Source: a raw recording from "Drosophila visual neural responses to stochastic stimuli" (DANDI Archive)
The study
The authors changed ion channel expression in single cell types of the Drosophila motion-detection circuit, to ask how the timing of excitatory and inhibitory inputs affects the speed tuning of the direction-selective T4 (light edges) and T5 (dark edges) neurons.

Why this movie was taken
It is one of many recordings, collected to compare manipulated flies with controls. By its label (T4T5_GC6f_Mi1) this female is a genetic control: Mi1 driver, no manipulation. The optic lobe of the living fly was imaged by two-photon microscopy (930 nm); T4 and T5 carry GCaMP6f, brighter when calcium rises. Left: fluorescence, fixed contrast. Right: dF/F against each pixel's 25th percentile in this clip, from -64.8% (black) to +694.5% (white). The clip is the first 780 of 14324 raw frames, 4 averaged per frame: 195 frames, 0 to 59.69 s at the stated 13 Hz (a series header says 3 Hz, taken to be an error). Visual stimuli were used in the session, but their identity and times here are not stored. Scale unknown; orientation may be rotated or mirrored. Stored frames appear motion-corrected, so black margins and jumps can occur (21 raw frames were moved back); stripes or uniform flicker are probably stray stimulus light. Slight smoothing; no bleaching correction.

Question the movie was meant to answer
How does calcium in control T4 and T5 neurons vary over time and across the field during a visual stimulus session?

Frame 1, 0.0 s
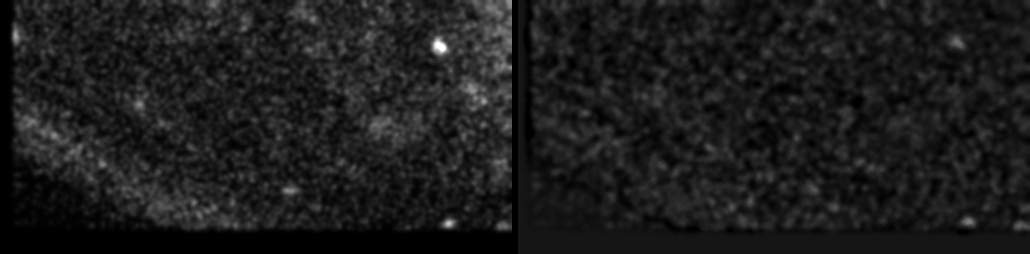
T4 and T5 neurons compute the direction of local motion in the fly's optic lobe. From other work, T4 dendrites in medulla layer 10 combine cholinergic excitation, chiefly from Mi1 and Tm3, with inhibition from Mi9, Mi4 and C3 (PMC8891015); T5 dendrites in the lobula receive Tm1, Tm2, Tm4, Tm9 and CT1 (PMC12548851). Because these inputs arrive offset in space and differ in speed, depolarisation is strongest for one direction. Four subtypes, one per cardinal direction, send axons to separate lobula plate layers (PMC5582866). Depolarisation lets calcium in through voltage-gated channels, and GCaMP6f reports it with some lag. In this control Mi1 keeps its normal channels, so the recording gives the reference for flies whose input timing is altered.

Right now the population is close to its low-calcium state. Baseline GCaMP6f is dim, strongest in an oblique band bordering dark, unlabelled space, probably a neuropil layer of T4/T5 processes, though the frame cannot say whether dendrites or axon terminals. dF/F is nearly uniform, and the texture along the band in the close-up is no stronger than noise. A few compact spots are bright. The slight dF/F rise at the brightest lies to one side of it, as expected if the tissue is a little displaced rather than if the process is active. No coordinated visual response is evident yet.

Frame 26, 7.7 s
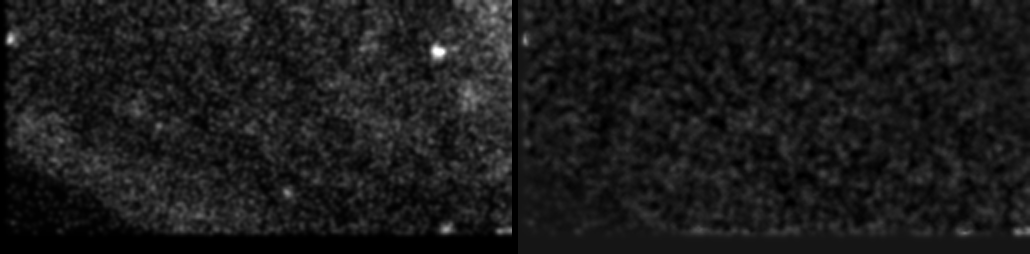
The T4 and T5 population stays near its low-calcium state over these eight seconds. dF/F remains at noise level along the oblique band and through the interior, with no rise shared by neighbouring processes. GCaMP6f transients typically last hundreds of milliseconds, so a strong, sustained response would probably have shown. Either no effective motion stimulus reached these neurons, or their responses were too brief or weak to stand out here. Quiet is what the circuit predicts without motion: excitation and inhibition arriving without the right sequence leave T4 and T5 below the level that opens many calcium channels.

The brightest compact spot stays bright throughout while its dF/F is near zero, so it holds a steady signal, from dense indicator or lasting high calcium, rather than firing in bursts. The intermittent brightening along the lower border is an edge effect of motion correction.

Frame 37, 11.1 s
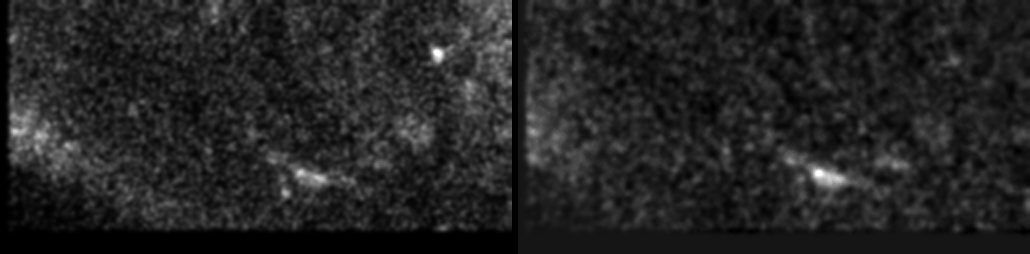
T4 and T5 neurons have left their quiet state and now respond in small groups, each at its own moment. From 8.6 s several separate interior patches raise calcium together, peaking at 8.9 s at about three times their resting fluorescence, then mostly falling by 9.2 s, about as fast as GCaMP6f can report. After a weaker interval, a distinct set of processes near the lower border, active from 10.8 s, rises several-fold by 11.1 s, as an elongated patch with thin extensions and a weaker neighbour. The oblique band brightens more gradually at the field's edge, from about 9.8 s.

The visual scene has probably changed too: a diffuse glow, present even in the unlabelled space beyond the band, climbs from 8 s, as stray light from a brightening screen would. The first patches therefore appear just as the light begins to change. The steady bright spot is nearly in the same place at 8.9 and 11.1 s, so tissue displacement is unlikely to explain the main patches. Each patch probably reflects T4 or T5 processes whose excitation outran inhibition when a local edge crossed their small receptive fields. Because the visual field is mapped across these neuropils, a moving stimulus would recruit different places in turn, but spontaneous activity remains possible without the stimulus times.

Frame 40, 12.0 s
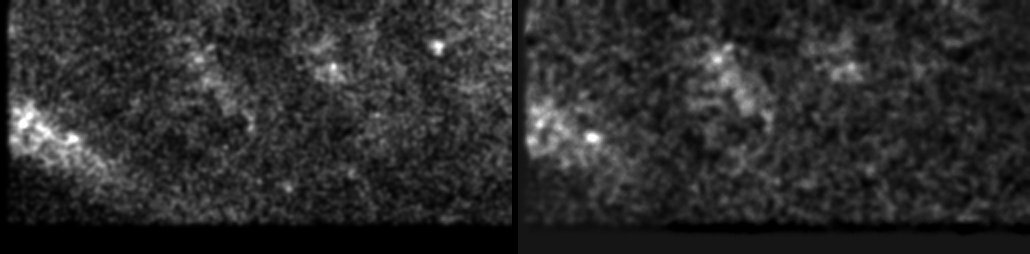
T4 and T5 processes are now recruited in sequence along a curved strip. The group active near the lower border at 11.1 s is joined by neighbours further up at 11.4 s. By 11.7 s the strongest calcium rise has moved to those neighbours while the first group fades, and by 12.0 s it lies further still, broader and weaker. Each site stays high for only about 0.3 to 0.6 s, and the steady spot shifts far less than the activity travels.

This strengthens the idea of an edge sweeping across the retinotopic map, each column's T4 or T5 cells being driven as it passes and then decaying. Conduction within one neuron would probably be much faster than this advance; spontaneous activity fits poorly, though no stimulus record confirms motion.

The oblique band also brightens overall, with one compact site rising sharply by 12.0 s, and a separate interior patch appears. These may be another layer or neuropil, or cells viewing another place.

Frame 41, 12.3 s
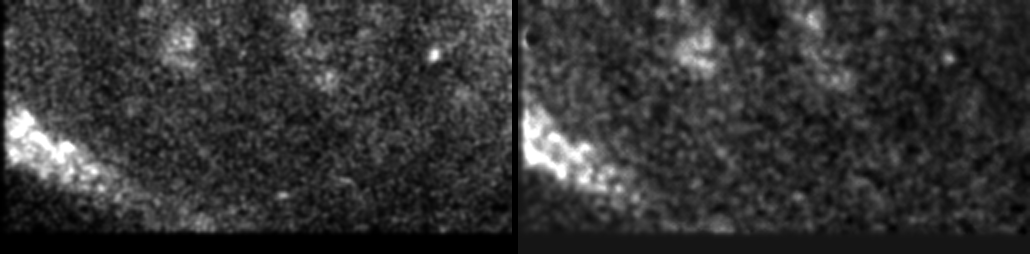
T4 or T5 processes in the oblique band now give the strongest response so far. This is the steep end of a climb that began at the field's edge near 10 s: there fluorescence already stood at almost four times rest at 12.0 s and is five times rest by 12.3 s. The middle of the band follows, and the thinner end joins only now, weakly. Closely packed, bead-like sites stand out, including probably the one that rose sharply at 12.0 s. They suggest varicose terminals or dendritic branches of many cells in one layer. Recruitment spreads over much of a second rather than arriving at once, but this slow, overlapping rise differs from the site-by-site handover inside. Many columns are probably driven within the same second.

That handover continues: the first strip's activity shrinks to a patch further along its path, and the second interior group gains a new site in a similar direction while its earlier site fades only partly. The diffuse glow outside the labelled tissue is still climbing, as if the screen keeps brightening, so one advancing light edge seen by two layers or neuropils is a simple guess for the parallel advances.

The steady spot shows the tissue jumped slightly, accounting for its own small dF/F rise but not for the band's much higher raw fluorescence.

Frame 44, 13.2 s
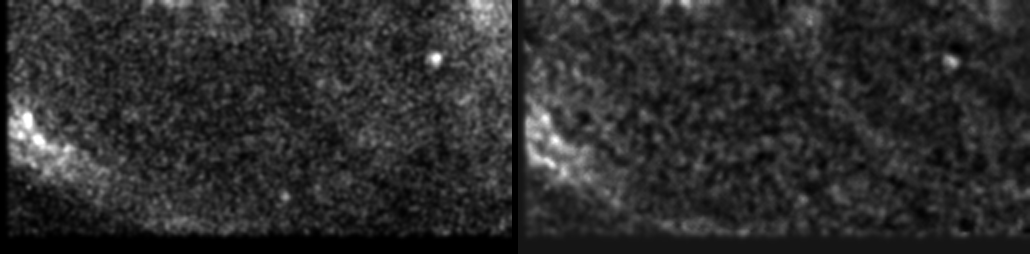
T4 or T5 processes in the oblique band pass their peak and begin to recover. Calcium climbs further to 12.6 s near the field's edge, stays high at 12.9 s, then drops steeply by 13.2 s. The drop probably combines renewed inhibition or lost excitation with calcium clearance, slowed by the indicator. The band's thinner end, the last to join, is also the first to fade, already halved by 12.9 s, so activity contracts toward the field's edge. An end that joins last and leaves first looks more like a weakly driven flank of the response than a place reached late by a passing edge. The last elevated beads lie at sites active before, suggesting fixed varicosities or branches rather than newly recruited cells.

Inside, both advances continue in the same direction. The first reaches the upper limit of the field at 12.6 s; in the second, the leading site peaks then while the trailing one fades. Both are weak by 13.2 s, so each place responds only briefly, as expected if a pattern passes through neighbouring receptive fields.

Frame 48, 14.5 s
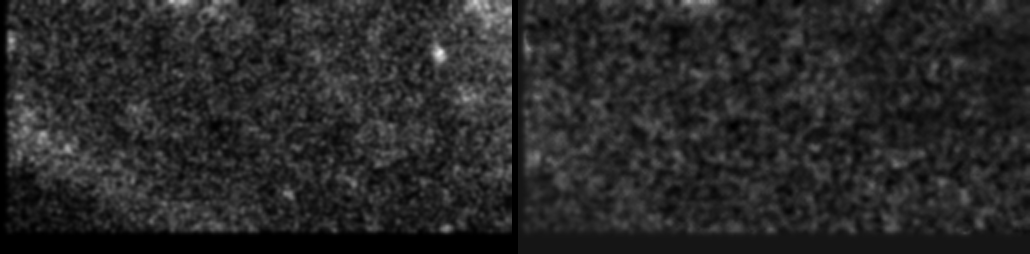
T4 and T5 processes in the oblique band are recovering, but not completely. The response halves again between 13.2 and 13.5 s, then falls more slowly, leaving a residue near the field's edge of about 60% above rest at 14.5 s, roughly a seventh of the peak. The fast phase is about the speed expected if calcium entry had largely stopped and pumps and buffers were clearing the rest, with GCaMP6f unbinding adding lag. The slow tail suggests that some residual calcium or weak drive remains, so not all of the band's brightness is resting indicator.

The interior stays quiet, with no new advance following the earlier two, although the diffuse glow outside the labelled tissue holds steady at its new high level. If that glow is stray stimulus light, the screen has stayed bright after the pattern passed. Lasting brightness alone would then not drive these neurons, as expected of cells that need motion. A brief brightening at the upper limit cannot be separated from edge effects.

The steady spot shifts back after 13.2 s and loses its small dF/F rise, so displacement contributed to the beads on the band's outer margin at the end of the response.

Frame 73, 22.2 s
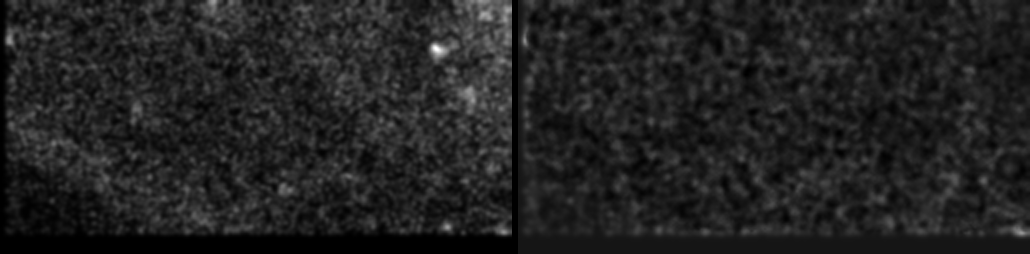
T4 and T5 neurons stay mostly in their low-calcium state for these eight seconds, with neither another band-wide response nor a sequential advance. One small interior group is an exception, and it responds twice: two adjacent sites roughly double their fluorescence at 16.3 to 16.6 s, return to baseline, and do so again at 20.9 s before falling by 21.5 s. The steady spot hardly moves at either time, so displacement is an unlikely cause. The same few processes probably depolarise briefly and locally, from weak visual drive or spontaneously; without recruited neighbours, nothing points to a moving edge.

The oblique band loses the tail of its response by about 17 s and then stays flat relative to its surroundings. A further slight dimming by 22.2 s is shared by the whole field, including unlabelled space, so it is not a change in the band's calcium. It probably means that stray stimulus light is starting to fall. Until then the glow stayed high while the neurons stayed quiet, which supports the view that steady light is a poor stimulus for T4 and T5.

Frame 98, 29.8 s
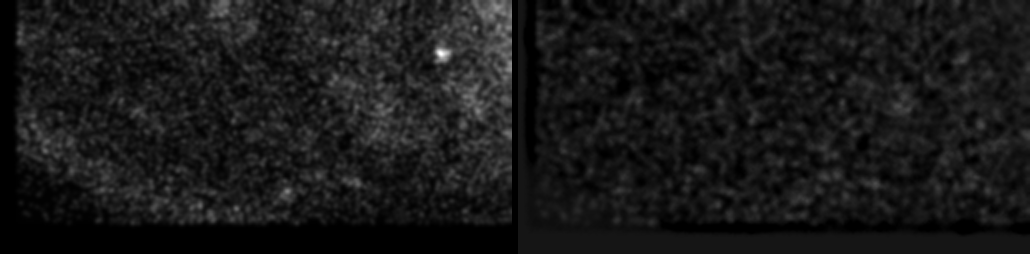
T4 or T5 processes in the interior respond strongly and in sequence, while the oblique band stays silent. Two sites near the lower part of the interior rise at 23.4 s. By 23.7 s both groups are larger and further on, the stronger at nearly four times its resting fluorescence; by 24.0 s they are advancing and fading, by 24.3 s the leading activity is high in the interior, and at 24.6 s a faint rise reaches the upper limit. This is the same direction, and largely the same strip, as the advance near 12 s, and the steady spot stays in place, so an edge probably crossed these columns again. A thin oblique line of processes between the band and this strip also lights faintly at 24.0 s.

The edge may be of opposite contrast. The diffuse glow outside the labelled tissue falls from 22 to 26 s, whereas it rose near 12 s. A dark edge would drive T5 but not T4 (PMC5582866). The band's silence would fit T4 dendrites in medulla layer 10, and the interior's response to both events would fit lobula plate layers that hold both cell types; this is inference.

The apparent activity from 26.2 to 28.9 s is brain movement, perhaps from the fly's own behaviour. The steady spot is displaced, then doubled, and dF/F rises along the band's shifted outline without matching raw brightening. By 29.8 s the spot is nearly back.

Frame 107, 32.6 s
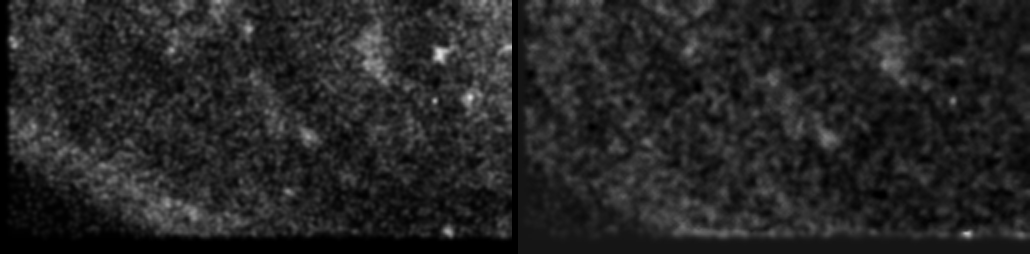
T4 and T5 neurons stay quiet for most of this interval, then begin another distributed response at its end. One small interior site, already slightly raised at the start, is highest at 30.8 s and back to baseline by 31.7 s, while the steady spot hardly moves, so this is probably a local depolarisation. dF/F elsewhere is near noise until 32.0 s.

By 32.6 s calcium is higher in an elongated patch near the steady spot and in a separate oblique streak of processes ending in a compact site. Both are brighter in raw fluorescence too, and the thinner part of the oblique band rises slightly. The patch and the compact site are the same two places that rose together at 8.9 s, nearly 24 s earlier, and again the diffuse glow outside the labelled tissue has just begun to climb. This repetition makes a response to the start of a visual stimulus much more likely than chance activity.

Brain movement still blurs the detail: the steady spot changes shape and tiny spots appear, as expected if the focal plane shifted a little. It is unlikely to raise the same two distant sites twice. No order of recruitment can be read yet.

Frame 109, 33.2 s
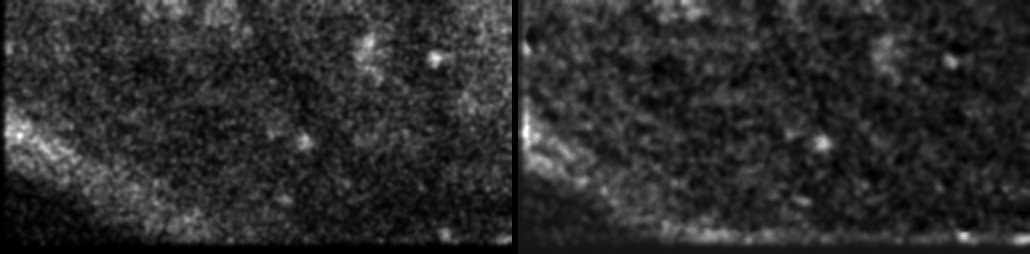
T4 or T5 processes in the oblique band are recruited again, now strongly enough to support a neural response. The band brightens slightly near the field's edge by 32.9 s, then clearly in both raw fluorescence and dF/F by 33.2 s, in elongated streaks along the layer. The steady spot moves only slightly, in a direction that could exaggerate the outer streak and the very edge but not readily the inner one, so calcium probably rose in many processes.

Inside, the diffuse streak fades by 33.2 s while its compact end stays high, and the elongated patch near the steady spot weakens. The neighbouring and tiny spots have gone, so focus is still shifting a little, and the steady spot's own small dF/F rise is displacement.

These interior sites lead the band as they did after 8.9 s, but the interval is shorter: the band then took more than two seconds to rise strongly, and now takes well under one. If the stimulus is repeated, its edge has probably entered the receptive fields from a different side or place. No interior advance is evident yet.

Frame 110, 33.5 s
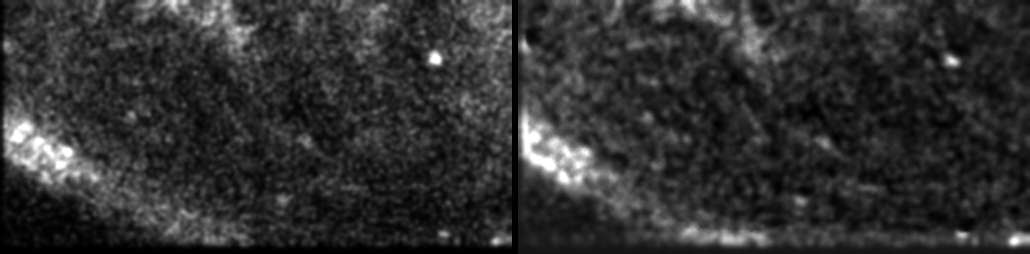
T4 or T5 processes in the oblique band now respond strongly. Within 0.3 s the dF/F at the end near the field's edge doubles, taking fluorescence to more than four times rest, while the thinner rest of the band brightens far less. The steady spot sharpens but barely moves from 33.2 s, so new displacement cannot explain this rise and a focus change would add little; this confirms the neural response suspected in the last note.

Bead-sized sites stand out as they did near 12 to 13 s, suggesting varicosities or branches of many cells depolarised together, probably by visual input to neighbouring columns. The dimmer line along the band's core is mostly how the indicator is distributed at rest; the relative rise is only a little smaller there. The tissue lies in a displaced position, as it did during the earlier response, so the very bright outer margin remains partly exaggerated.

Meanwhile the compact interior site and the patch near the steady spot fade, as processes at the upper limit brighten along an oblique streak. Drive may be passing between columns, but the order is too sparse to show a sweep.

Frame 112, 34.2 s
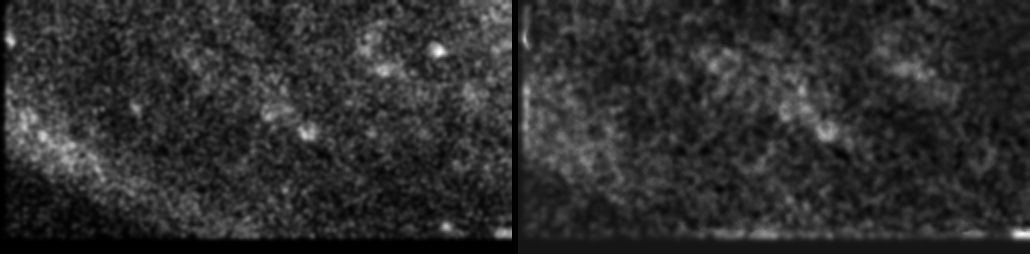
T4 and T5 processes in the oblique band recover while interior processes are recruited in sequence. The beaded response keeps about four fifths of its peak at 33.8 s and about two fifths at 34.2 s, a fall seen in raw fluorescence too, as expected once drive ends and calcium is cleared.

Inside, activity leaves the upper limit, appears as a thin oblique streak at 33.8 s and reaches deeper sites by 34.2 s; a weaker group beside it takes a similar path. The steady spot shifts the opposite way, so displacement cannot create this advance, and the sweep doubted in the last note is now likely.

It runs opposite to the advances near 12 and 24 s, and in a neighbouring strip, about a tenth of the field's width to the side, rather than back along the same one. T4 and T5 axons with different preferred directions end in adjacent lobula plate layers (PMC5582866), so an edge has probably crossed the retinotopic map in the other direction and driven the adjacent, oppositely tuned layer. Because the band responds in both directions, its cells are unlikely to share one preferred direction. The compact site at the leading end is the one active at 32.6 s and 8.9 s, perhaps driven again by the moving edge.

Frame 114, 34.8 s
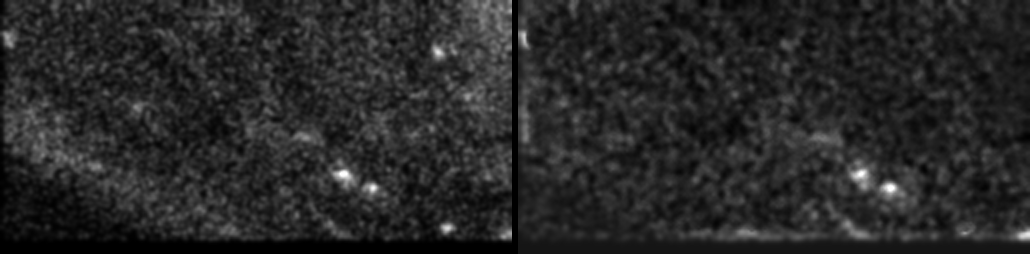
T4 or T5 processes continue the interior sweep in the same direction, handing activity from one discrete site to the next toward the lower border, where the advance near 12 s began. The compact site that led at 34.2 s peaks at 34.5 s, as a weaker site appears ahead of it. By 34.8 s the first is nearly spent, while calcium is high at or beside that second site and at a third still further along. The steady spot barely moves, and raw fluorescence rises too, so these are neural responses.

Because each place rises and decays rather than one patch sliding, an edge probably drives successive columns. The response has narrowed from a diffuse group to small bright spots, perhaps varicosities of a few strongly driven cells, though focus may contribute.

The weaker parallel group moves slightly onward, then fades into noise. The oblique band is back at dF/F baseline and its raw fluorescence still dims, consistent with calcium clearance. A short process near the lower border brightens, but edge effects make it uncertain.

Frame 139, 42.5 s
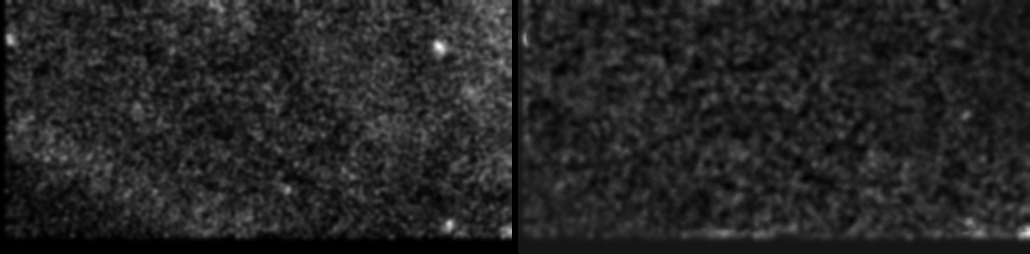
T4 and T5 neurons end the interior sweep and return to their low-calcium state, much as they did after the response near 12 to 13 s. Both bright sites, the faint process behind them and the short process near the lower border are at baseline in dF/F and raw fluorescence by 36.0 s, with no active site further along. The short process, doubted in the last note, therefore probably did respond, since the edge artefact beside it persists. The edge has probably left these receptive fields, or the stimulus has stopped.

The oblique band brightens modestly near the field's edge at 37.2 s, weakly in dF/F too, and is back by 38.8 s. This may be a small, local depolarisation, far weaker than at 33.5 s, though a slight focus shift could contribute. By 42.5 s the band is dimmer, consistent with slow calcium clearance or focus drift. A compact interior spot sharpens at 40.0 and 41.2 s without a clear dF/F rise, so it probably reports focus rather than activity.

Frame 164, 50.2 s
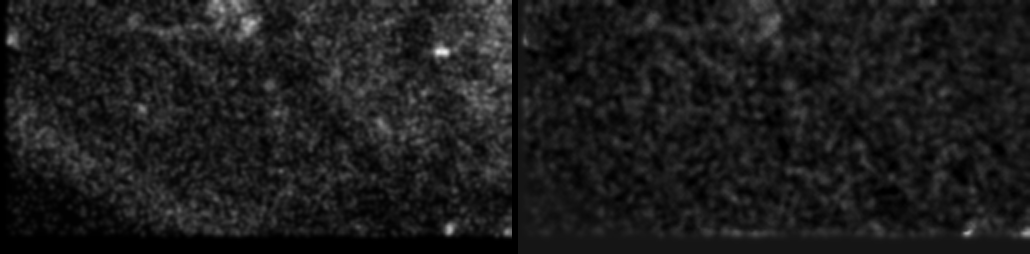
T4 or T5 processes in the interior respond strongly and in sequence once more, between quiet periods. dF/F stays near noise through 45.2 s. At 45.5 s a branching cluster at the upper limit rises abruptly, among the strongest signals of the recording. By 46.2 s this has largely gone and two compact sites further down peak at four to five times rest, while a broad, lobed group alongside also moves away from the upper limit. Both are fading by 46.5 s, when the second group is lower still, and little remains by 47 s. Raw fluorescence agrees and the steady spot hardly moves, so an edge probably swept toward the lower border. The activity keeps to the strip used near 34 s, the one neighbouring that of the advances near 12 and 24 s, so the same direction-tuned layer was probably driven again.

The oblique band stays silent, as near 24 s, and the diffuse glow outside the labelled tissue again falls, from 44 to 50 s. A faint oblique line between band and strip lights at 46.5 s. A dark edge, driving T5 but not T4, remains the likely explanation, and the band is then probably rich in T4 dendrites.

The upper cluster rises again, more slowly, to nearly three times rest at 49.5 s, with weak activity at the two compact sites. This lasts too long for a passing edge; lingering drive is possible, and focus or movement may contribute.

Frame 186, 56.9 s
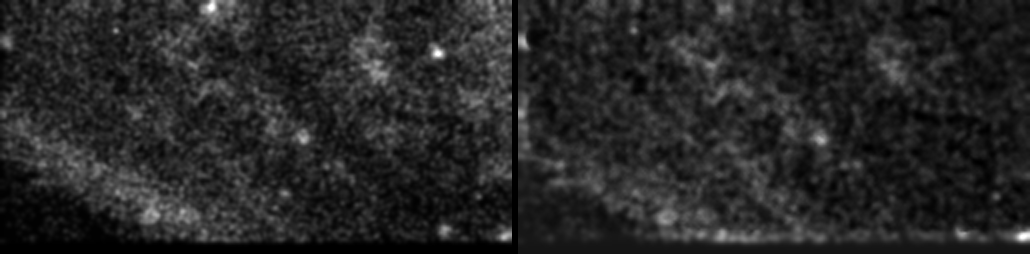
T4 and T5 neurons stay near their low-calcium state until about 56 s, then begin a third distributed response. dF/F and raw fluorescence rise together from 56.6 s in an oblique interior streak ending in a compact site, by 56.9 s in an elongated patch near the steady spot, and along the thinner part of the oblique band, which has a bead where it nears the lower border. The patch and compact site are the two that rose at 8.9 s and 32.6 s, so they respond every 24 s, each time as the diffuse glow outside the labelled tissue begins to climb. Such regularity points to a repeating visual stimulus rather than spontaneous activity.

Tissue movement adds little: the steady spot moves only slightly, though tiny spots appear and the cluster at the upper limit changes to a single point, suggesting a small focus change. This could explain some of the diffuse rise along the band but not the return of the same sites. No sequence can be read yet.

The upper cluster kept a declining dF/F until about 54 s, so its slow brightening was probably not focus alone; weak, lasting calcium may have contributed.

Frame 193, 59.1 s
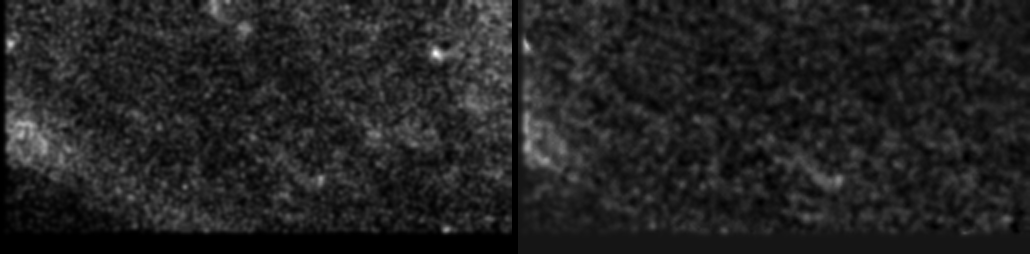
T4 and T5 processes complete one brief response, then begin another in different places. The elongated patch near the steady spot is at its highest at 56.9 to 57.2 s in dF/F and raw fluorescence, while the compact interior site fades. Such opposite changes are hard to blame on a focus shift alone, so the patch probably carried real calcium. It weakens by 58.2 s, and the interior sites are near baseline at 58.5 s. The thinner part of the band roughly doubles its fluorescence at 57.2 s and then recovers; the steady spot is almost in place, so movement inflated this only partly.

From 58.8 s, calcium rises again in the band near the field's edge, and by 59.1 s this end is clearly active at more than twice rest. An interior streak also appears, ending in a compact site near the lower border. The steady spot hardly moves, favouring neural drive. This repeats the order seen after 8.9 s: the same two sites, a gap of about two seconds, then the band's edge and an interior site near the lower border. The same stimulus may therefore be starting again, though no sweep can be read yet.

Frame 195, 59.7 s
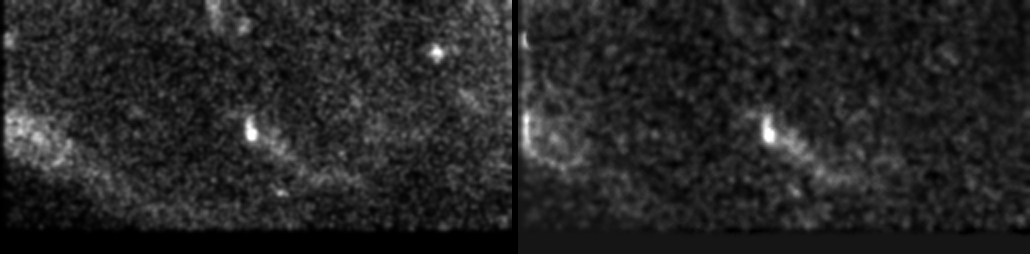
T4 or T5 processes in the interior now respond as a clear sequence, so the sweep that could not be read at 59.1 s is probably real. The streak's compact end and its neighbours rise several-fold by 59.4 s, with a weaker site ahead. By 59.7 s they have faded to a tail, and calcium is highest in a new, elongated site still further on, away from the lower border and toward the oblique band's active end. Raw fluorescence agrees and the steady spot hardly moves. An edge probably drove successive columns, leaving decaying calcium behind it. The advance uses the same strip and the same direction as at 11.1 to 11.7 s, 48 s earlier, and not the neighbouring strip that carried activity toward the lower border near 34 s.

The oblique band near the field's edge keeps rising, to almost three times its resting fluorescence by 59.7 s; the very edge is unreliable. At the matching moment, 11.7 s, it stood about as high, before the surge of 12.3 s. The clip ends here, so the modest level does not show that the band responds less this time.

